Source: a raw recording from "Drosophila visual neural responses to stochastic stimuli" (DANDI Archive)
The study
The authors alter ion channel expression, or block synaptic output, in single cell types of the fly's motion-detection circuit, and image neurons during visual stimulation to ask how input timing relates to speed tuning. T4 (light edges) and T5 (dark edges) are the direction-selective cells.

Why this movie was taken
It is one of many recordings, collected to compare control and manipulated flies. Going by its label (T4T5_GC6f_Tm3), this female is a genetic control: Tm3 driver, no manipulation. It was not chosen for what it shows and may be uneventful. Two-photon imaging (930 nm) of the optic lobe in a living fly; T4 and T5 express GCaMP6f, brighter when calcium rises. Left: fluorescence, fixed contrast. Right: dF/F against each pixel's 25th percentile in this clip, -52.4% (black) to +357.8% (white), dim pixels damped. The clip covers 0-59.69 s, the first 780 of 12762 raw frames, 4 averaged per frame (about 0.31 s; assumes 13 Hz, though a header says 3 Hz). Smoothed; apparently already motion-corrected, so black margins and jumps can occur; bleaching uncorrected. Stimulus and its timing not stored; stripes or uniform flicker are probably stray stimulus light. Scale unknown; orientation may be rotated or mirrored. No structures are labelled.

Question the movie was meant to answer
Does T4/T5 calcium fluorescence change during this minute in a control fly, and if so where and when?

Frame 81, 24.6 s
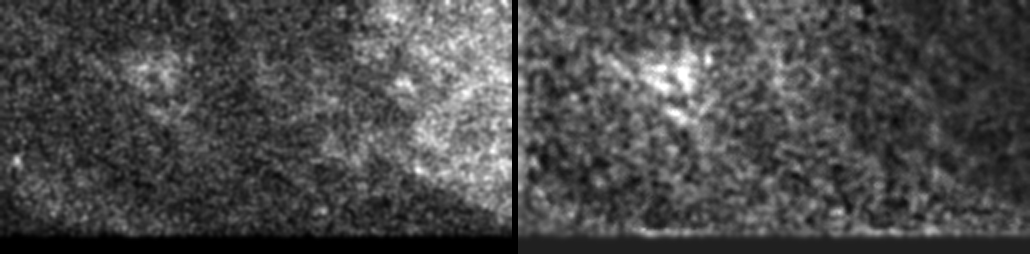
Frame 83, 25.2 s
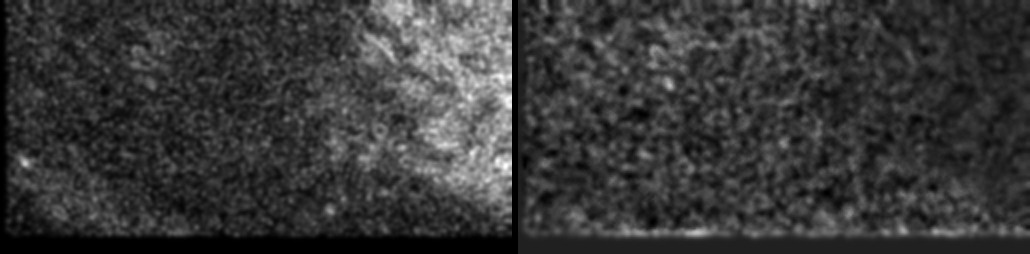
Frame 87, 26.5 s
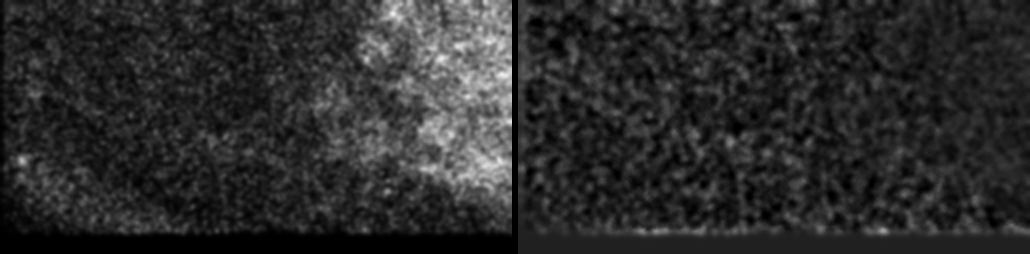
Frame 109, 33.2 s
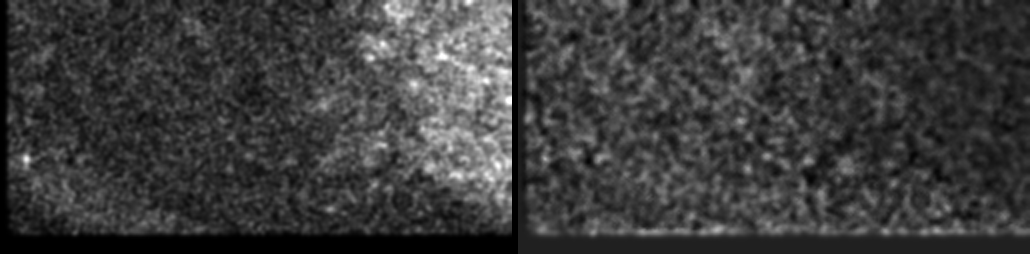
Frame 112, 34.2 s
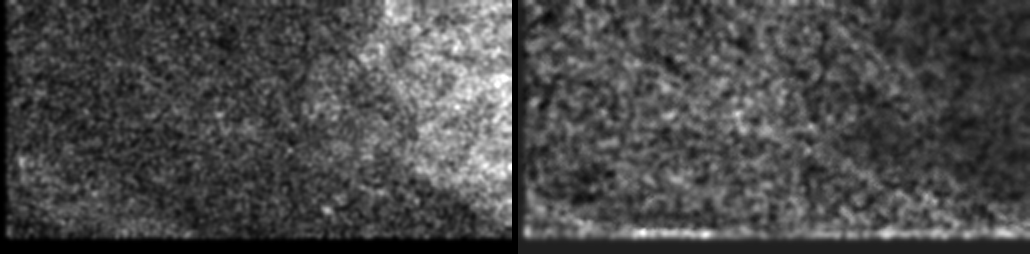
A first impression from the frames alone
A border clump and a distant neurite light up together for dark edges in both directions of travel. Seen: at 23.7 s a very bright border clump and a long shallow neurite on the far side of the dim tissue are raised in the same frame. At 46.8-47.4 s, when activity runs the other way, a clump in nearly the same border position again coincides with a thin line of similar slope and place. Both happen while the stray light falls. The first light pass gives no comparable border clump; the second gives only a weak one at 35.1 s. Known: T5 terminals of one direction subtype share a lobula plate layer, while dendritic regions contain all subtypes mixed. Inference: this site may be a less direction-sorted compartment, such as T5 dendrites or a bundle of mixed axons, with the neurite belonging to the same cells. Alternatively, two oppositely tuned terminal groups may lie side by side.

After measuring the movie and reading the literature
One fly-brain spot answers both dark-edge directions
In one control fly, a small patch of motion-detecting nerve tissue and a distant thin fibre lit up together in two of two dark passes that seemed to travel in opposite directions, while most of the other responding tissue preferred one of the two.

What cannot be tested comes first. There is no stored stimulus, depth stack or tracing, and this clip holds two dark passes. Cell identity, and whether line and clump belong together, are therefore inference. The prediction of the simplest account, two visibly separate layers, mostly failed.

T4 and T5 terminals are sorted by preferred direction into lobula plate layers (known), so a spot that answers both directions is worth checking.

The observation holds. In 2 of 2 falls of stray light, in one fly, a compact clump beside the bright mass and a thin line across the dim tissue brightened together (frames 77-79 and 153-155). Their traces correlate at 0.83, and 0 of 185 time shifts match that, but outside the two events r is 0.12. In the second event the neurite peaks one averaged frame before the clump. The whole length of the line rises both times. In the light passes the clump stays below z 2.6, apart from a small spot beside it.

Activity crossed the field in reversed order in the two dark passes (r -0.86 and +0.89), which suggests opposite edges. The clump with its upper extension reverses too; its core shows a gradient only in the second pass.

The left stripe is directional (median index 0.72), with the two passes 15-28 pixels apart. The clump patterns align best at 1 pixel, although row centroids differ by 2-6. Clipping limits this: the core is saturated at the peaks, so equal strength is not shown there. Outside the clipped zone the index is -0.11, 270 pixels are active in both, and the detailed patterns do not correlate. Without registration, overlap falls from 0.55 to 0.32. Both directions drive the clump; by how much each is unknown.

Could processing have made this? Averaging four raw frames hides order within 0.31 s and can make close events look simultaneous; display clipping can equalise peaks; the excerpt is 780 of 12,762 raw frames. None can create the line or clump, which recur in place and have no counterpart in 47 quiet frames.

Among four other flies, 1 of 74 active windows was similarly balanced, against 2 of 11 here, both on the clump. Three of these flies responded weakly to dark edges, so the negatives are soft.

I favour unresolved opposite T5 terminals with a mixed fascicle (about 35%), not far ahead of T5 cells tuned across the edge axis (25%) or a stray non-selective OFF cell (22%). Dendrites, the first reader's idea, are less likely (10%).

The nearest opened paper, PMC5582866, reports selectivity as layer averages. What is left as new is one paired clump and line in one fly. The source paper could not be opened.

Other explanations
1. T5 cells whose preferred axis lies across the edge motion, answering both edges (about 25%). For: near-complete overlap, 1 px best shift, a single line. Against: the clump is at least as bright as the left stripe (388 and 401, clipped, against 369), where a weaker response is expected. Tuning width untested.
2. One or a few sparsely labelled OFF cells that are not direction-selective (about 22%). For: one line and one compact clump together 2 of 2 times, in 1 of 5 flies. Against: nothing in the record about off-target expression; no morphology.
3. T5 dendrites, as the first reader proposed (about 10%). For: subtypes mixed there. Against: the clump lies next to the bright mass, on the side opposite the faint arc that looks more like a dendritic layer (inferred).
4. Independent structures sharing a retinal position (about 5%). Two events cannot exclude it.
5. Artefact (about 3% for the event). Registration matters to overlap (0.32 without, 0.55 with) but not to the existence of either event. Clipping can make the core look equal.

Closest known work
Nearest: PMC5582866 (opened, passages read). T4/T5 project by direction to four layers, four of each per column, selectivity about 0.8 for ON and OFF edges averaged per layer. Same: directional stripe here (0.72). Differs: clump near 0. Left as new: one compact both-direction OFF clump paired with a line, 2 of 2 passes, 1 fly.
PMC8769539 (opened, passages read): ON/OFF edges in T4/T5 terminals, six functional subtypes, a broad noise distribution beside the tuned ones; its contrast and direction criteria would probably drop such a patch (my inference). No neurite pairing seen.
PMC5047565 (opened, passages read): diagonal motion activates regions overlapping those of two cardinal directions. Same: pixels shared between directions. Differs: not opposite dark edges.
PMC6361130 (opened, one passage): T4/T5 development; nothing on this.
PMC8371135, PMC6917495, PMC12724164, PMC13211874: search results only, not opened.

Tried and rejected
Fourier registration failed on a library argument, replaced by brute-force correlation. Drift or stray light as cause: rejected. Two ordinary side-by-side layers: disfavoured (offset 1-6 px against 15-28). Whole-field dark flash: disfavoured by reversed order, although the core shows no OFF2 gradient. Equal strength in both directions: withdrawn for the core because of clipping. A light-edge analogue (steep line, frames 42-43): seen by eye, but the trace peaks in one frame and correlates only 0.22 with the upper-left clump, so not claimed. ON1/ON3 overlap in the CT1-block movie (0.55): different polarity and genotype, not used.

